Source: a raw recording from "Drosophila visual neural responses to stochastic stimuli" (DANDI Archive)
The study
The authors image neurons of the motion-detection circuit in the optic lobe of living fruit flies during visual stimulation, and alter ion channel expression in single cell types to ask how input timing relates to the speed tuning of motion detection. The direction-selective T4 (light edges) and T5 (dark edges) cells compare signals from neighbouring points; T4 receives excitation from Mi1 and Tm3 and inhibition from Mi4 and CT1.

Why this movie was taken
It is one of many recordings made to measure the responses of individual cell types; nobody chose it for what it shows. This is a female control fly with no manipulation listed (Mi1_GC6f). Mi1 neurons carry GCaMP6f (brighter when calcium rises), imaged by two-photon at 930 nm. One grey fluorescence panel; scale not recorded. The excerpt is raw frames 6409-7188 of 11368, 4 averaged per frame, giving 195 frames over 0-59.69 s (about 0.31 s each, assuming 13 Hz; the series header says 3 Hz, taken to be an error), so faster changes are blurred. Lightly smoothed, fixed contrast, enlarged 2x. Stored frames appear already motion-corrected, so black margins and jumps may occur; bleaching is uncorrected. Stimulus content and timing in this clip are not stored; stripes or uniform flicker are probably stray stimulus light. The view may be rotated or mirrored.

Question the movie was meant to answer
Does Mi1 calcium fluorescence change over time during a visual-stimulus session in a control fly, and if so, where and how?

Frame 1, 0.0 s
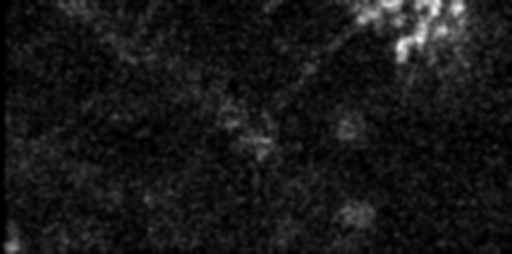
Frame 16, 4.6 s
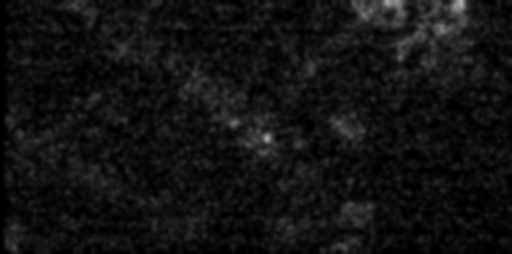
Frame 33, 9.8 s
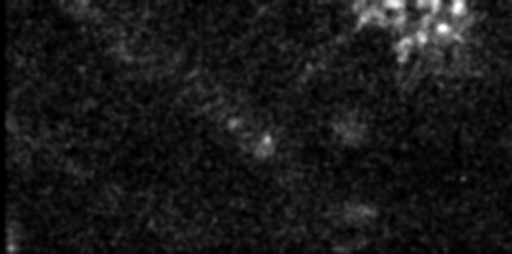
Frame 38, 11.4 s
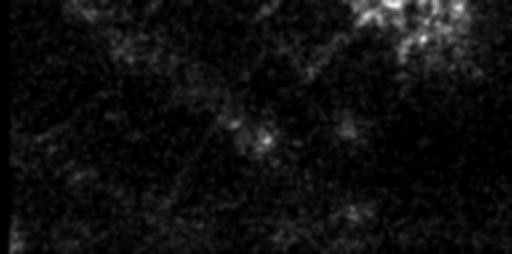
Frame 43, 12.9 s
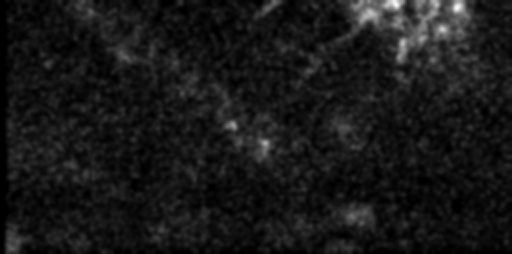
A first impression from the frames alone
The 'somata' probably are not somata: one lies on the band's line, the other inside neuropil between two arbor layers. Frames: extending the patchy band in a straight line past its bright swellings reaches the farther rounded body. The nearer body lies between the band and the cluster. Established: fly optic-lobe neuron somata sit in the cortex outside the neuropil, not between medulla layers. Inference: the farther body may be a middle-layer (M5) arbor of another Mi1 column, which would explain its modest brightening with the 29.5 and 43.4 s surges. The nearer, steady body may be an out-of-focus arbor, glia or another non-responding structure. This weakens the notes' 'somatic calcium' reading and the use of the nearer body as a resting soma control.

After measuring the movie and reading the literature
Two blobs doubtfully labelled as nerve cell bodies
Of two dim round spots in a fly-brain movie that were called nerve cell bodies, one lies in line with a layer of nerve branches and brightens with the neurons, and the other lies between two branch layers and barely changes, but the movie cannot say what either spot is.

The tests that would decide this, a z-stack and a nuclear marker, cannot be run on one plane. Everything about identity below is inference from two bodies in one fly.

Mi1 is a columnar medulla neuron with outer, middle (M5) and inner arbors and a cell body outside the neuropil (established; PMC10256145 says so for ON-pathway interneurons). A round spot between two arbor layers is therefore not expected to be an ordinary Mi1 soma.

The positions are as the first reader said. Averaging all frames shows a bright cluster, a middle band, presumed M5, and a dim lower-left layer. The straight band passes 3.9 px from the farther body's centre. A curved fit misses by 18 px and the band is faint for about 70 px before it, so alignment is suggestive. The nearer body is 59-78 px off the band, toward the cluster.

The signals differ. The farther body follows the cluster under three local backgrounds (r=0.66-0.75, p at the test's floor of 0.006). The nearer body hardly does (r=0.17-0.19, p=0.19-0.33), and would have reached 0.61 with the farther body's gain. Its brightness also falls 12-24% over the clip, depending on the measure. It should not serve as a resting-soma control.

The proposed identity, an M5 arbor, is weaker than I first wrote. One of 5 band swellings responds as strongly as the farther body; 4 of 5 are about two to four times weaker. Three of 4 rounded patches at or beyond the lower-left layer track the cluster as well. Some may be somata, so following the cluster cannot separate arbor from soma. The farther body prefers the near-edge part of the cluster, but so does a body in the opposite corner. Background falling to its right and a similar quiet body below fit a rim. M5 arbor and rim soma are now about equal, 45% each.

Other flies do not settle it. None of 4 usable movies shows a body this large between layers; the compact spots measured there are 10-12 px, neurite-sized. Rounded bodies outside layers track in some cases (r=0.73) and not others (0.09, -0.03).

Averaging did not create the bodies: they are in single frames and stay within 2 px. One focal plane could still give a false alignment, merge structures at different depths, or hide a nuclear void. A one-minute excerpt with unknown stimulus limits the trace comparisons.

The source paper could not be opened. What remains is a labelling caution resting on known anatomy: the locations are confirmed, the soma label is unproven, and the proposed replacement is unproven too.

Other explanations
1. Mi1 soma at the medulla rim or out of plane: far about 45%, near about 25%. For: soma-like size; both near x=380, where band and fibres below the cluster stop; tracking rounded patches elsewhere in the movie (3 of 4). Against: no void, no cell-body fibre; near has inter-layer-like background (about 12 at x=390-410 in its rows). In other flies the evidence is mixed: the round bodies in rec_15982391 and rec_15982648 do not track (r 0.09, -0.03), but a second, edge-cut body in rec_15982391 does (r 0.73).
2. Glial or off-target cell (near): about 30%. For: hardly tracks. Against: medulla astrocyte-like glia anchor cell bodies at the neuropil border. No marker.
3. Out-of-focus arbor or neurite bundle (near): about 35%. For: lies close to the extended line of a fibre pair. Against: that fibre tracks the cluster (r=0.42) and near hardly does.
4. Scattered light, motion or display causing far's signal: under 5%. Three local backgrounds agree; near and the lower body lack the signal. Single-plane projection or defocus could, however, produce the apparent shape, alignment and missing voids.
5. Layers reversed: whether the cluster is M9/10 or M1 is not recorded; if the cluster is M1, patches beyond the lower-left layer are less likely to be Mi1 somata.

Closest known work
- PMC10256145 (opened), nearest: Mi1 GCaMP6f two-photon imaging at M10 terminals; states that somata of ON-pathway interneurons lie outside the medulla. Same cell, indicator and anatomical rule; differs in not discussing rounded bodies. What is left as new: only a doubt about two labels in one clip.
- PMC6079023 (opened): Mi1 imaged over layers 8-10, called its largest arbor area; suggests, does not prove, that the cluster is M9/10.
- PMC13211874 (opened): Mi1 terminal responses; passages read say nothing on Mi1 somata.
- PMC5435463 (opened): T4-input connectome; Mi1 arbors define columns in M9/M10.
- PMC5567088 (opened), PMC10619882 (opened): medulla astrocyte-like glia, cell bodies at the neuropil border, lateral ones running along M7/8; no Mi1 imaging.

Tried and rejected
- Tracking as a sign of arbor rather than soma: rejected; 3 of 4 rounded patches at or beyond the lower-left layer also track. My first report cited only the non-tracking bodies of other flies.
- 'Poorly tracking' bodies in other flies as a soma control: mixed; in rec_15982391 one body gives r 0.09 with the bright arbor but 0.59 with its adjacent dim layer (background not ringed), and a second gives 0.73. A dim layer there also tracks weakly (0.24-0.29), so weak tracking does not mark somata either.
- Claim that far exceeds all M5 swellings 2.5-4 fold: narrowed; 1 of 5 is similar.
- Proposed check, far vs band swellings: r 0.13 and 0.27; does not support M5.
- Nuclear-void test: inconclusive.
- Background as neuropil edge: about 2 grey levels, suggestive; points to a rim for far.
- Low-pass fit: far needs none, the corner body about 0.6 s; weak at 0.31 s sampling.
- Near's raw r 0.40: shared background.

